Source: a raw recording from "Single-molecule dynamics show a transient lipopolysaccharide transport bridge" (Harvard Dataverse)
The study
The authors film bacteria (inferred to be live Escherichia coli) in which one subunit of the LPS transport machine (LptA, B, C, D or E) is fluorescently labelled. The machine carries LPS from the inner to the outer membrane.

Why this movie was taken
It is one of many tracking recordings, made for each subunit in turn. Here the inner-membrane-anchored subunit LptC is labelled (yellow to white; tag and dye unknown) in untreated cells, with no recorded stimulus. TIRF lights only the side of each cell next to the coverslip. Blue shows cell bodies from one inverted phase-contrast still taken about 27 s earlier and repeated in every frame, so it cannot show change and may be slightly offset. 150 frames, 0.10 s apart, 0 to 15.2 s, the start of a 61 s recording; a spot-rich 30.7 µm square, 0.080 µm per pixel. Smoothed, static background subtracted, fixed contrast (brightest objects saturate), no bleach or drift correction. Spots can vanish by bleaching, blinking or leaving the lit zone; some may be dye on the glass.

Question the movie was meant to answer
Where do labelled LptC spots appear, do they move or stay in place, and how long does each remain visible?

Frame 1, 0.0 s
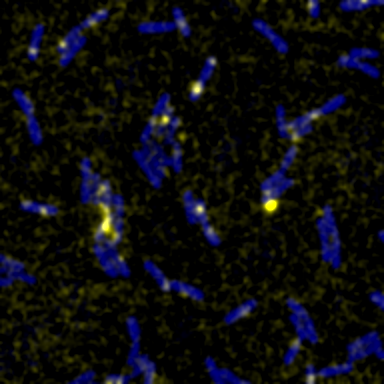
These rod-shaped bacteria, probably *E. coli*, must keep supplying lipopolysaccharide (LPS) to the outer leaflet of their outer membrane. From other work, the ATPase LptB, working with LptF and LptG, extracts LPS from the inner membrane and passes it to LptC, whose single transmembrane helix anchors a periplasmic domain. LptC hands LPS to LptA, which bridges the periplasm to LptD and LptE in the outer membrane. LptC that is not part of a bridge should drift within the fluid inner membrane, whereas LptC in a bridge should be held nearly still by the outer-membrane end. Tracking labelled LptC therefore tests whether bridges form and how long they last, with bleaching limiting the apparent lifetimes.

At the start, labelled LptC is sparse and uneven: several isolated cells carry one or two compact spots along the body or near a pole, while many neighbours show almost none. Fainter haze on some cells could be LptC moving fast enough to blur, or out-of-focus label. The elongated signal within one cell cluster and the saturated spot at the edge of another are too bright to assume single complexes; they may be several molecules, aggregates or dye on the glass. One frame cannot yet separate bridged from drifting LptC.

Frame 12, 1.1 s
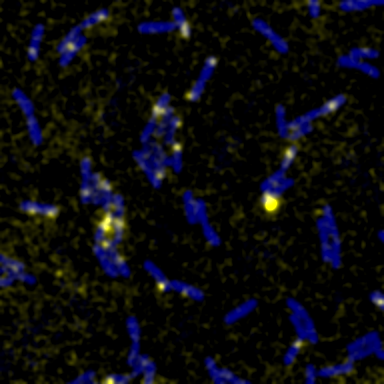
Labelled LptC now shows both behaviours expected of a protein that is sometimes held and sometimes free in the inner membrane. In one isolated rod, the spot at one pole keeps its place for the whole 1.1 s, while its brighter partner near the other pole dims, recovers and wanders over roughly 1 µm along the cell. The first could be LptC held in a bridge and the second probably drifting LptC, but a pole can also confine a free molecule, so a second of stillness is not proof.

Other spots come and go. In two cells lying end to end, the brighter signal switches from their junction to the far end and back, about 3 µm. Both ends are lit together at 0.3 and 0.8 s, so different molecules are involved, blinking or entering the lit zone. A weaker spot near the middle of the far cell stays almost still beside them, a hint of held LptC away from the poles. The crowded cluster reshuffles but stays bright, suggesting many molecules. The saturated spot stays put, still compatible with an aggregate or dye on glass.

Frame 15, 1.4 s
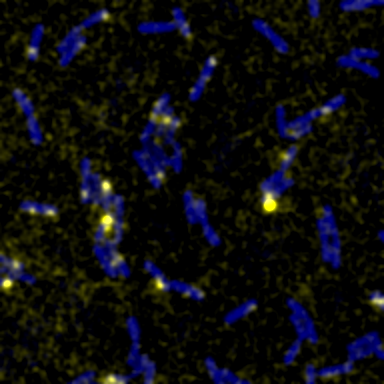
Labelled LptC again separates into molecules that hold position and signals that come and go. In the short, isolated rod beside the brightest cluster, both spots stay about 1.5 µm apart through all four time points, moving by no more than roughly 0.1 µm. That fits LptC held from outside the fluid inner membrane, probably by a bridge, although 0.3 s is too short to prove it. The spot at the end-to-end junction also stays lit in place.

In the upper part of the brightest cluster, a broad LptC signal sharpens into a compact spot by 1.2 s and remains so through 1.4 s. It sharpens where its peak already lay, so LptC at this site probably lit up more strongly or stopped blurring; no molecule is seen arriving and being captured. Elsewhere, one rod's polar spot almost fades out by 1.3 s while its opposite pole stays labelled, and a new spot appears beside another cluster. Bleaching, blinking or movement could explain either change, so neither marks a bridge breaking or forming.

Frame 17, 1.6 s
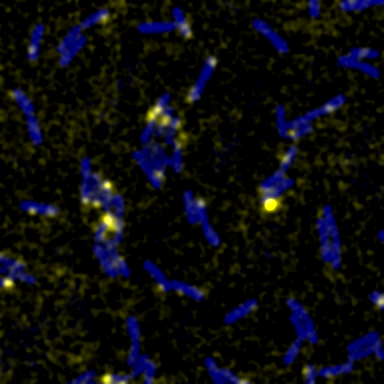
LptC in the short rod beside the brightest cluster stays held: its two spots remain about 1.5 µm apart from 1.1 to 1.6 s, although one now dims and broadens. Freely drifting membrane protein should usually have wandered visibly in half a second, so bridging gains some support, though pole confinement remains possible.

Within the brightest cluster, a weaker LptC spot shifts about 0.5 µm between 1.4 and 1.5 s, then stays put. One unbridged molecule could diffuse that far and stop, but a second molecule lighting up nearby would look alike. The neighbouring cluster's upper cells resolve from a diffuse band into several spots, too crowded to follow individually.

The junction spot between the end-to-end cells dims abruptly by 1.6 s without a visible track leading away, which fits blinking or bleaching better than release. An isolated rod labelled at one pole regains signal at the other, by relighting, return or a different molecule.

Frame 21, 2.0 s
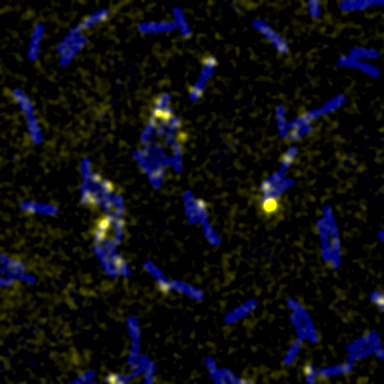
Some labelled LptC continues to be held in place while neighbouring molecules move or go dark. The clearest case is a spot in the upper part of the brightest cluster, which stays within about 0.2 µm from 1.6 to 2.0 s, away from an obvious free pole. That fits LptC anchored in a bridge better than free drift. A weaker neighbour lights up at 1.8 s and stays put, too briefly to count as capture. Lower in the cluster, the brightest signal stays put to 1.8 s, then shifts roughly 0.4 µm by 2.0 s and gains a companion; drift or changing overlap among several molecules could produce this.

In the end-to-end cells, the dimmed junction spot stays faintly visible to 1.9 s, then a brighter signal appears at 2.0 s, roughly 0.3 µm closer to the pole. The offset means this need not be the same held molecule relighting: LptC may have moved, or a second one lit up. The short rod's two spots persist to 1.9 s, then one fades. Another cluster's edge spot disappears within 0.1 s without a visible track, so bleaching, blinking or fast departure could explain it; it is not evidence of bridge breakage.

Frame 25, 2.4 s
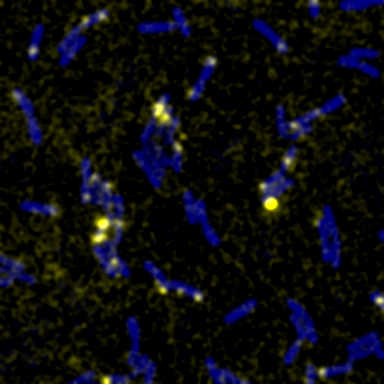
Labelled LptC stays at several fixed sites, and this interval clarifies the end-to-end cells. Their junction spot stays lit from 2.0 to 2.4 s, at the place slightly closer to the pole, while the far end lights up about 2.8 µm away. With both present at once, at least two molecules are involved, which supports the earlier reading that signal was not hopping between sites. A faint second signal about 0.7 µm back along the junction cell suggests another molecule there.

In the brightest cluster, the lower main spot and a fading upper spot each remain within roughly 0.2 µm for these 0.4 s, as expected for LptC tethered to the outer membrane. The lower companion brightens and shifts slightly, probably through slow movement or changing overlap.

In the short rod, the remaining spot has almost vanished by 2.3 s and a faint one appears near the other end by 2.4 s. Crossing nearly 2 µm that quickly is unlikely for a membrane protein, so another molecule probably lit up. Loss of the first spot therefore says nothing about bridge breakage.

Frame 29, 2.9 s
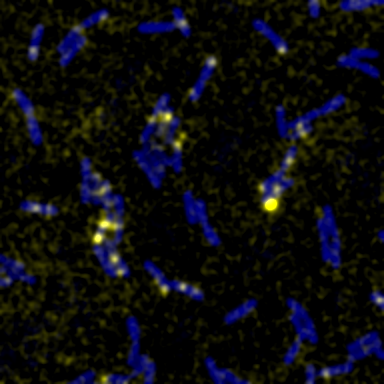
Labelled LptC remains at several fixed sites, now for about half a second while neighbouring signals change. In the brightest cluster, the main lower spot keeps its position to 2.8 s as it dims, and the companion wanders only about 0.2–0.3 µm. Dimming in place fits bleaching or blinking of several tethered molecules better than release into the inner membrane. The arm seen beside the main spot at 2.9 s reaches toward an adjacent cell; LptC cannot cross between cells, so other molecules probably lit up there.

In the short rod, two spots reappear by 2.6 s and stay roughly 1.0–1.3 µm apart to 2.8 s before the polar one fades. Whether these are the earlier molecules relighting is unclear.

The end-to-end pair gains a distinct third spot between the junction and far end, so at least three molecules are present. In the neighbouring cluster, the uppermost spot is lost by 2.9 s without a traceable path, so this is not evidence of bridge breakage.

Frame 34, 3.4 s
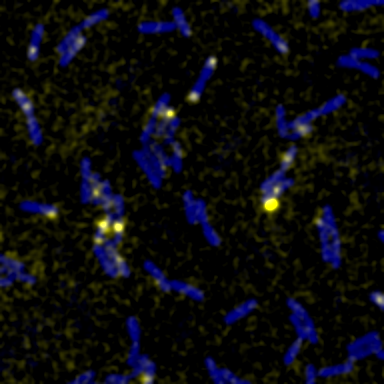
LptC again shows both states, and one flank of the neighbouring cluster gives the best candidate here for a free molecule. One spot there moves along the cell edge in small, same-direction steps, covering roughly 0.7–0.8 µm from 2.9 to 3.3 s, before disappearing by 3.4 s. That continuous path fits an unbridged protein diffusing in the inner membrane, though overlapping blinkers could mimic it. A spot just outside the cell outline stays fixed beside it until 3.3 s; because it may be dye on glass, its stillness does not show bridging.

In the brightest cluster, the main LptC site holds for the full 0.5 s, as tethering predicts. The arm resolves into a separate site that brightens by 3.4 s, supporting the two-source reading.

The short rod's signal switches about 1.2 µm between 3.1 and 3.2 s, again probably different molecules. The main junction spot of the end-to-end pair goes dark at 3.1 s without visible departure, leaving a faint neighbour for another 0.3 s, so bleaching or blinking is likelier than bridge loss.

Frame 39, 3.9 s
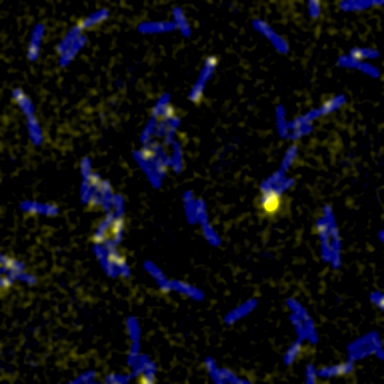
Labelled LptC loses its compact arrangement in the brightest cluster: the two strong sites hold through 3.5 s, then break into a shifting group of spots by 3.6–3.7 s and a broad, weaker signal by 3.9 s. Sharp spots persist in other cells, so defocus is unlikely. Each site probably contained several molecules, some of which bleached, blinked or moved. Release from bridges is possible, but no single track shows it.

In the short rod, LptC signal shifts from one end to the other, about 1.4 µm in 0.3 s, passing through intermediate positions. Two spots coexist at 3.6 s, and the speed is high for one membrane protein, so several molecules lighting in turn remain likely.

In the neighbouring cluster, a new spot stays nearly still from 3.6 to 3.8 s, then broadens and shifts about 0.35 µm, suggesting slow or briefly confined LptC. Its upper spot and the isolated rod's polar spot stay put while flickering, consistent with tethering.

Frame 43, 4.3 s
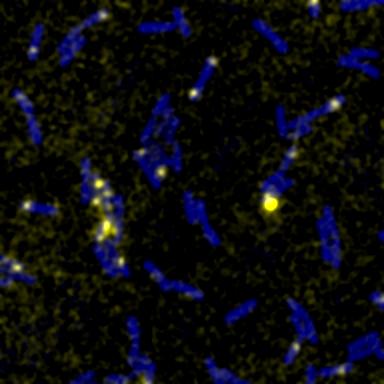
LptC gathers back into compact spots in the brightest cluster. In its upper part, haze at 3.9 s sharpens into a spot by 4.2 s that has not moved by 4.3 s. One molecule may have slowed or been captured, but newly lit dyes would look the same. In its middle, two separated sites give way to a bright, merged signal between them, so the earlier dispersal did not mean this label was exhausted.

In the short rod, one LptC spot follows a continuous path, creeping about 0.4–0.5 µm toward the nearby pole in 0.4 s. That fits a slowly diffusing, unbridged molecule better than the earlier end-to-end jumps did. The isolated rod's two polar spots hold from 4.0 s, compatible with tethering or polar confinement.

The end-to-end junction relights near its earlier site, then goes dark by 4.1 s as signals appear in one cell and then the other. LptC cannot cross between cells, so these are different molecules, and no bridge loss is shown.

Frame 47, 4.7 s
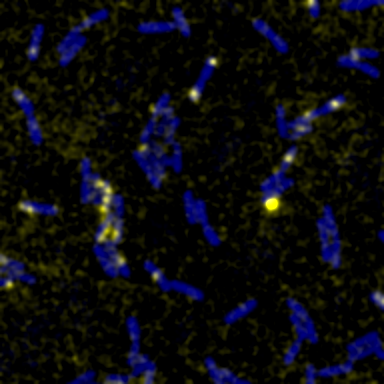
LptC in the upper part of the brightest cluster stays where it had gathered, even as its surroundings light up. The upper spot dims after 4.3 s and is joined by neighbours up to about 0.8 µm away, but its own peak remains within about 0.15 µm of the same place to 4.7 s. Several sites lit together mean more than one molecule; persistence of the original one fits tethering, though its capture was never tracked. Below it, a site brightens at 4.5–4.6 s and stays put, while the merged signal in the middle resolves into separate spots.

In the short rod, the LptC signal that had crept poleward now stays near that pole, stretching slightly. The pole may simply be trapping a diffusing molecule, so stopping there does not show bridging. The isolated rod's two polar spots also persist, one lit at its pole since the start and the other since 2.9 s.

The end-to-end cells are both labelled at 4.6 s, about 3 µm apart, confirming separate molecules. In the neighbouring cluster, the edge spot, already visible nearby in the previous interval, shifts about 0.3 µm by 4.7 s, possibly unbridged LptC.

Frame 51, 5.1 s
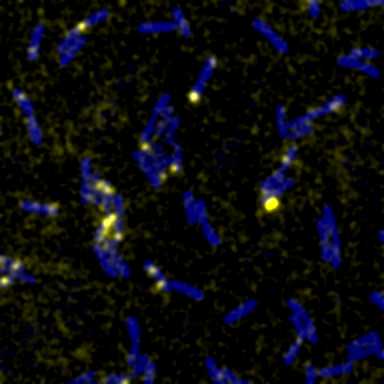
Several LptC molecules are held while their neighbours move or blink. In the upper part of the brightest cluster, two sites about 0.7 µm apart each stay within about 0.3–0.4 µm from 4.7 to 5.1 s as the signal around them changes. That fits tethering to the outer membrane. Lower down, the brightest LptC signal holds from 4.8 to 4.9 s, shifts about 0.6 µm by 5.0 s, then brightens and elongates. The brightening suggests added labels, so this is not a clean track of one molecule.

Between the short rod's poles, LptC signal switches again, but both are lit together at 5.0 s, so at least two molecules are present and none need have crossed the cell.

In the neighbouring cluster, the edge spot that shifted by 4.7 s now stays nearly still. Capture of a drifting molecule is possible, but 0.3–0.4 s cannot distinguish it from a pause or a different dye. The isolated rod's two polar spots now differ in kind: one has stayed within a few hundredths of a micrometre since the start, 5.1 s, while the other, lit since 2.9 s, wanders by several tenths around its pole. The first looks tethered; the second may be free LptC confined by the pole.

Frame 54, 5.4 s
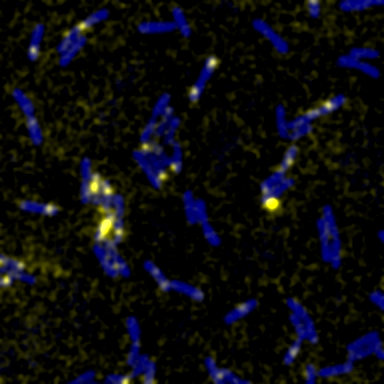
Several LptC molecules stay held while others move or change brightness. In the upper part of the brightest cluster, one site stays within about 0.15 µm from 5.1 to 5.4 s, completing a full second in place, while neighbouring LptC spreads into a ring, then condenses into a brighter spot. That stability beside such turnover fits tethering. The ring's collapse probably reflects several molecules blinking or drifting, not one being captured. Lower down, the main signal breaks into several sites lit together by 5.2–5.3 s and merges again about 0.4 µm from where it was, again not a clean track.

Three spots in the neighbouring cluster keep their places, one brightening. Both polar sites of the isolated rod persist, but the brighter pole switches; both stay lit, so no molecule need have crossed the cell.

In a long rod angled out of another group, LptC that had kept near the free tip since 4.0 s shifts about 0.4 µm inward between 5.2 and 5.3 s, then stops. This could be unbridged diffusion or another molecule lighting up. The end-to-end cells' far end relights at 5.2 s and fades by 5.4 s, consistent with blinking.

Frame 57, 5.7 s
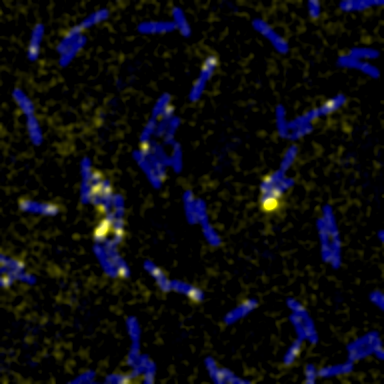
LptC at some sites stays held while nearby signal turns over. In the brightest cluster, a spot beside the main lower signal stays within about 0.1 µm from 5.4 to 5.7 s, even as the main signal stretches and its centre shifts about 0.4 µm. Tethering to the outer membrane explains such steadiness well, although 0.3 s remains brief.

At the cluster's lowest cell, a spot emerging near the pole by 5.5 s moves about 0.2 µm, then stops and brightens. This may be unbridged LptC slowing, but polar trapping or another dye could look the same.

The isolated rod's lower polar spot disappears between 5.5 and 5.6 s after about 2.6 s, with no clear path leading away. In the same frame a second LptC signal appears about 0.5 µm from the steady upper-pole spot; crossing some 2 µm in 0.1 s is too fast for a membrane protein, so it is probably another molecule. Two of the three fixed spots in the neighbouring cluster also fade, one abruptly. Bleaching or blinking is likelier than bridge breakage. The short rod's opposite pole relights at 5.7 s while its first spot holds, again requiring two molecules.

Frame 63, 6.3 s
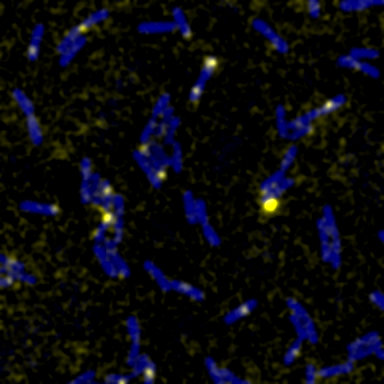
LptC gives clear evidence for being held away from a pole. In the long rod angled out of a cell group, one spot stays at the same place from 5.7 to 6.3 s, and has done so since 5.3 s, over 1 µm from the free tip. Polar trapping cannot easily explain this, so a bridge to the outer membrane is the likely anchor, though other membrane attachments remain possible. In the brightest cluster's upper part, an LptC site lit since 4.4 s also holds as its brighter neighbour fades.

Lower in that cluster, the main site dims in place from 6.0 to 6.3 s, while a site about 1.4 µm away becomes compact by 6.0 s and holds. Both are lit at 6.0 and 6.1 s, so different molecules are probably involved, not one moving. The steady companion goes dark between 6.0 and 6.1 s without a path, so bleaching or blinking is likelier than bridge loss.

In the isolated rod, an LptC signal appears in the lower half by 6.0–6.2 s, about 0.5 µm inside the former polar site, and moves toward that pole by 6.3 s. A mobile, unbridged molecule explains this better than the old spot relighting in place.

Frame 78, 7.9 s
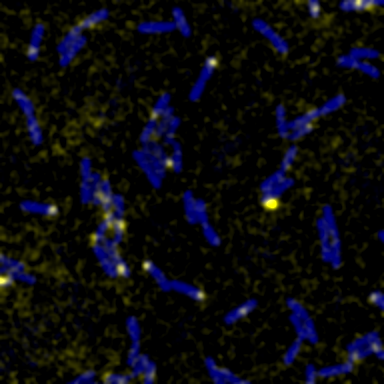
LptC holds at several sites for more than a second. In the long angled rod, the spot away from the pole brightens and stays within about 0.3 µm to 6.9 s, then is gone by 7.1 s. That makes about 1.6 s in place since 5.3 s, strengthening the case for an outer-membrane anchor. The neighbouring cluster's left-edge spot keeps within about 0.2 µm from 6.3 to 7.6 s and has been lit near there for almost 3 s, but poles meet there, so trapping remains possible. Neither loss shows a path, so these are minimum dwell times, not bridge lifetimes. The brightest cluster's main site dims, then relights at its former position and holds to 7.5 s, as tethered molecules that blink would. Its upper held spot dissolves into shifting haze.

Two cells give good candidates for unbridged LptC. In the isolated rod, the signal heading poleward at 6.3 s reaches the lower pole by 6.6 s, then lingers there until 7.3 s. In the short rod, one signal advances about 1.5 µm toward a pole from 6.6 to 7.9 s in small steps, slowly enough for an unbridged membrane protein, although several molecules lighting in turn could imitate it. Another spot lit at the opposite pole confirms more than one molecule.

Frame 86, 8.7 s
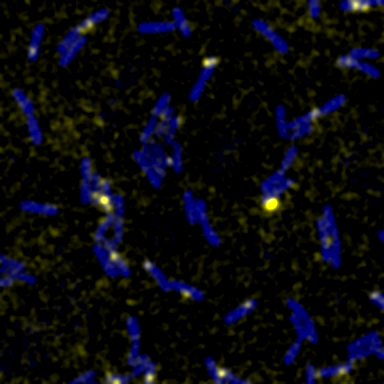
Labelled LptC moves inward from the far pole of one end-to-end cell, giving another candidate for an unbridged molecule. It stays near that pole until 8.4 s, then covers about 1 µm in three same-direction steps by 8.7 s. That is fast for an inner-membrane protein, especially if LptC still carries LptB, LptF and LptG, against which its helix packs in published structures [PMC6744409]. Release from a bridge could explain the start, but so could a free molecule leaving a polar trap, or different dyes lighting in turn. The partner cell's polar spot dims and relights in place, as blinking would produce.

In the brightest cluster, a middle site holds from 8.0 to 8.4 s while LptC about 1.4 µm away brightens. Both are lit at 8.6 s, so no single molecule crossed. The lowest cell's polar spot dims as another appears about 1.2 µm away, probably a different molecule.

The neighbouring cluster's lower spot holds for 0.8 s while dimming, compatible with tethering, but it lies at a cell edge and could be dye on glass.

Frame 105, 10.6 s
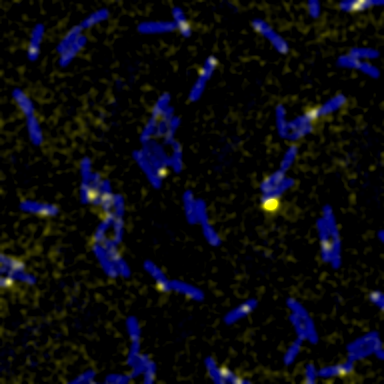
LptC moves, stops and moves again in the far end-to-end cell, the behaviour expected of a molecule held briefly. The signal that came inward by 8.7 s stays within about 0.2 µm near mid-cell to 9.4 s, growing brighter, then drifts roughly 0.7–0.8 µm back toward its pole by 9.9–10.0 s and is gone by 10.2 s. A short-lived bridge could pause it, but its unusual brightness suggests a second label may contribute. Near the cells' junction, another LptC signal lights at 9.3 s and settles into one place from 10.2 s.

In the short rod, LptC drifts about 1.3 µm toward the opposite pole from 9.3 to 10.4 s, while a separate spot near the first pole flickers; this is a good candidate for unbridged LptC. In a short rod touched by another cell's tip, two spots about 1.1 µm apart instead hold within 0.2 µm for about a second from 9.1 s, then give way to one nearer mid-cell.

Where the long angled rod meets its group, LptC holds from 9.3 to 10.6 s. This fits tethering, but a pole there could also trap it. In the brightest cluster, the lower site stays within about 0.3 µm to 10.0 s, then dims in place, as bleaching or blinking would produce.

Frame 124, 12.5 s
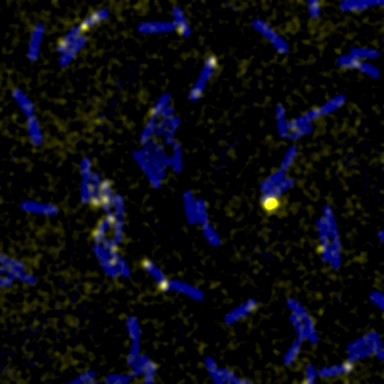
LptC near the end-to-end cells' junction gives a long steady dwell: settled since 10.2 s, it stays within about 0.3 µm to 12.5 s, apart from one dark frame at 11.7 s. Its return within about 0.2 µm of the same place is what a held, blinking label would do. That strengthens the tethered reading, although the adjoining pole could trap a free molecule. The same cell's far pole lights by 11.6 s, about 2 µm away and with both lit, so at least two molecules are present. The isolated rod's upper-pole spot outlasts it, still in place and never dark since the start.

In the brightest cluster, LptC on the outer flank becomes compact by 11.2 s, peaks at 11.9 s and dims in place, shifting no more than about 0.4 µm. A site about 1.5 µm away is lit at 10.9 s, weakens, then relights in place, as a held, blinking label would. The upper main signal drifts and disperses.

The short rod's LptC switches between ends about 2.6 µm apart within 0.3 s, and both ends are lit at 11.5 s, so different molecules lit in turn. The spot where the long angled rod meets its group is gone by 10.9 s, without evidence of bridge breakage.

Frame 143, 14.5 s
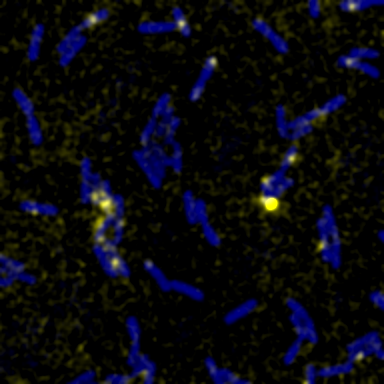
LptC is held again away from a cell pole. Where one rod's tip touches the side of a short rod, a spot near the short rod's middle stays within about 0.1 µm from 12.9 to 14.5 s, one of the stillest sites in the field. If the molecule belongs to the short rod, polar trapping cannot explain this, so a bridge is the likely anchor. The isolated rod's upper polar spot also persists while LptC near its lower pole returns, wanders and flickers, as a confined but unbridged molecule might.

In the end-to-end cells, the junction LptC goes dark by 12.7 s after about 2.4 s in one place, as does the far-pole signal. The junction loss leaves no visible path and gives only a minimum dwell time. The far pole relights by 14.2 s, from a blinking or a new molecule.

In the brightest cluster, LptC signal redistributes among several sites, too crowded for tracks. The lowest cell's spot peaks at about 13.1 s, disappears, then returns within about 0.3 µm by 14.5 s, compatible with a held molecule that blinks. In the outer rod beside the saturated spot, LptC lights up and has been steady since 13.8 s, roughly 0.9 µm from the free tip, though its arrival was not tracked.

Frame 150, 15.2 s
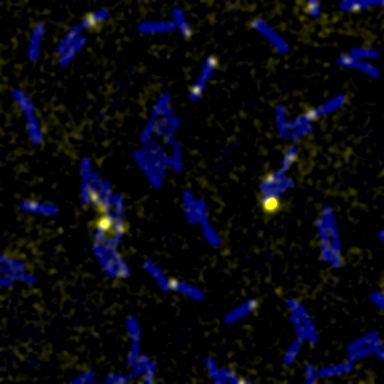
LptC loses one of its better held sites away from a pole. In the short rod touched by another cell's tip, the mid-cell spot lasts until 14.7 s, about 1.9 s in all. By 14.8 s it is replaced by two spots about 0.7 µm to either side; one moves to its pole and fades, the other settles near the opposite pole. LptC released from a bridge could move that far, but two spots mean at least one other molecule lit up.

In an angled rod of another group, LptC more than 1 µm from the free tip stays within roughly 0.25 µm throughout, again favouring tethering over polar trapping. In the outer rod beside the saturated spot, LptC also keeps its place, now for about 1.4 s.

In the brightest cluster, an upper site holds from 14.7 s. The main signal does not travel: a site already lit at 14.8–14.9 s brightens by 15.0 s as its neighbour 0.9 µm away fades, then flares by 15.2 s, so several labels probably contribute. The lowest cell's spot fades as a weaker neighbour, already visible, brightens and holds near the pole; these are different molecules. By 15.0–15.2 s LptC lights at the end-to-end junction, but within the other cell's pole, so it is different LptC from the earlier dwell.

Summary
In earlier work, Lpt proteins form periplasmic bridges carrying LPS from inner to outer membrane. Bridged LptC should stay nearly still, as TolA does when a colicin couples it to outer-membrane proteins [PMC5852019]; unbridged LptC should drift. Here LptC shows both. About half of the 0.6 s track segments spread by less than 0.1 µm and the rest wander, whereas in a companion movie of outer-membrane LptD every segment is that still. Spots held away from poles in a long angled rod (5.3–6.9 s), a short rod touched by another cell (12.9–14.7 s) and the rod beside the saturated spot (13.8–15.2 s) fit tethering, probably by bridges. In the isolated rod, upper-pole LptC never goes dark from 0.0 to 15.2 s and stays within about 0.1 µm when alone, while LptC at the opposite pole wanders several tenths of a micrometre. Probable free molecules drift in the short rod (6.6–7.9 and 9.3–10.4 s), the isolated rod (6.0–6.6 s) and one end-to-end cell (8.4–10.0 s). Many signals blink, bleach or overlap, especially in the brightest cluster. The end-to-end junction relights repeatedly, at sites 0.4–0.7 µm apart and finally in the other cell, so not always with the same LptC. No frame shows a bridge forming or breaking.

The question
Partly. LptC appears sparsely along cell bodies, near poles and at cell junctions, with marked differences between cells. Some spots stay within 0.1–0.3 µm: 5.3–6.9, 12.9–14.7 and 13.8–15.2 s away from poles, and 10.2–12.6 s near a junction with one dark frame. Others drift about 1–1.5 µm in roughly half a second to 1.3 s. Visible times range from one or two frames to about 2.5 s for most steady spots, and to the whole 15.2 s for the isolated rod's upper pole, where a second molecule also visits. Most are minimum dwell times, because losses show no clear path and resemble bleaching or blinking; total signal falls by about 30%. The saturated spot persists, but may be aggregated label or dye on glass. Bridge lifetimes therefore remain unanswered.

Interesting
1. In the far end-to-end cell, LptC moves about 1 µm inward, stops near mid-cell for 0.7 s, then drifts back (8.4–10.0 s). A weaker spot held nearly the same place at 0.0–1.4 s. This could be brief capture in a bridge at a preferred site. Confidence is low: the inward move is fast and the stopped spot unusually bright, so two labels may contribute. Look for move–stop–move tracks at lower labelling density and map the stops along many cells.

2. LptC stays at the isolated rod's upper pole throughout and recurs at the brightest cluster's main site. A long-lived bridge, or several clustered, might explain it, but replacement by new molecules, polar geometry or aggregates could look similar. The persistence is certain, the cause is not. Image LptC with LptD in two colours, and measure blinking in fixed cells.

3. The neighbouring cluster is bright at 2.4 s but nearly dark by 15.2 s, while the brightest cluster still glows. Cells may differ in LptC amount or labelling efficiency, or this may be bleaching from different starting amounts. Confidence is low. Compare total LptC with labelled LptC per cell and follow complete bleaching curves.

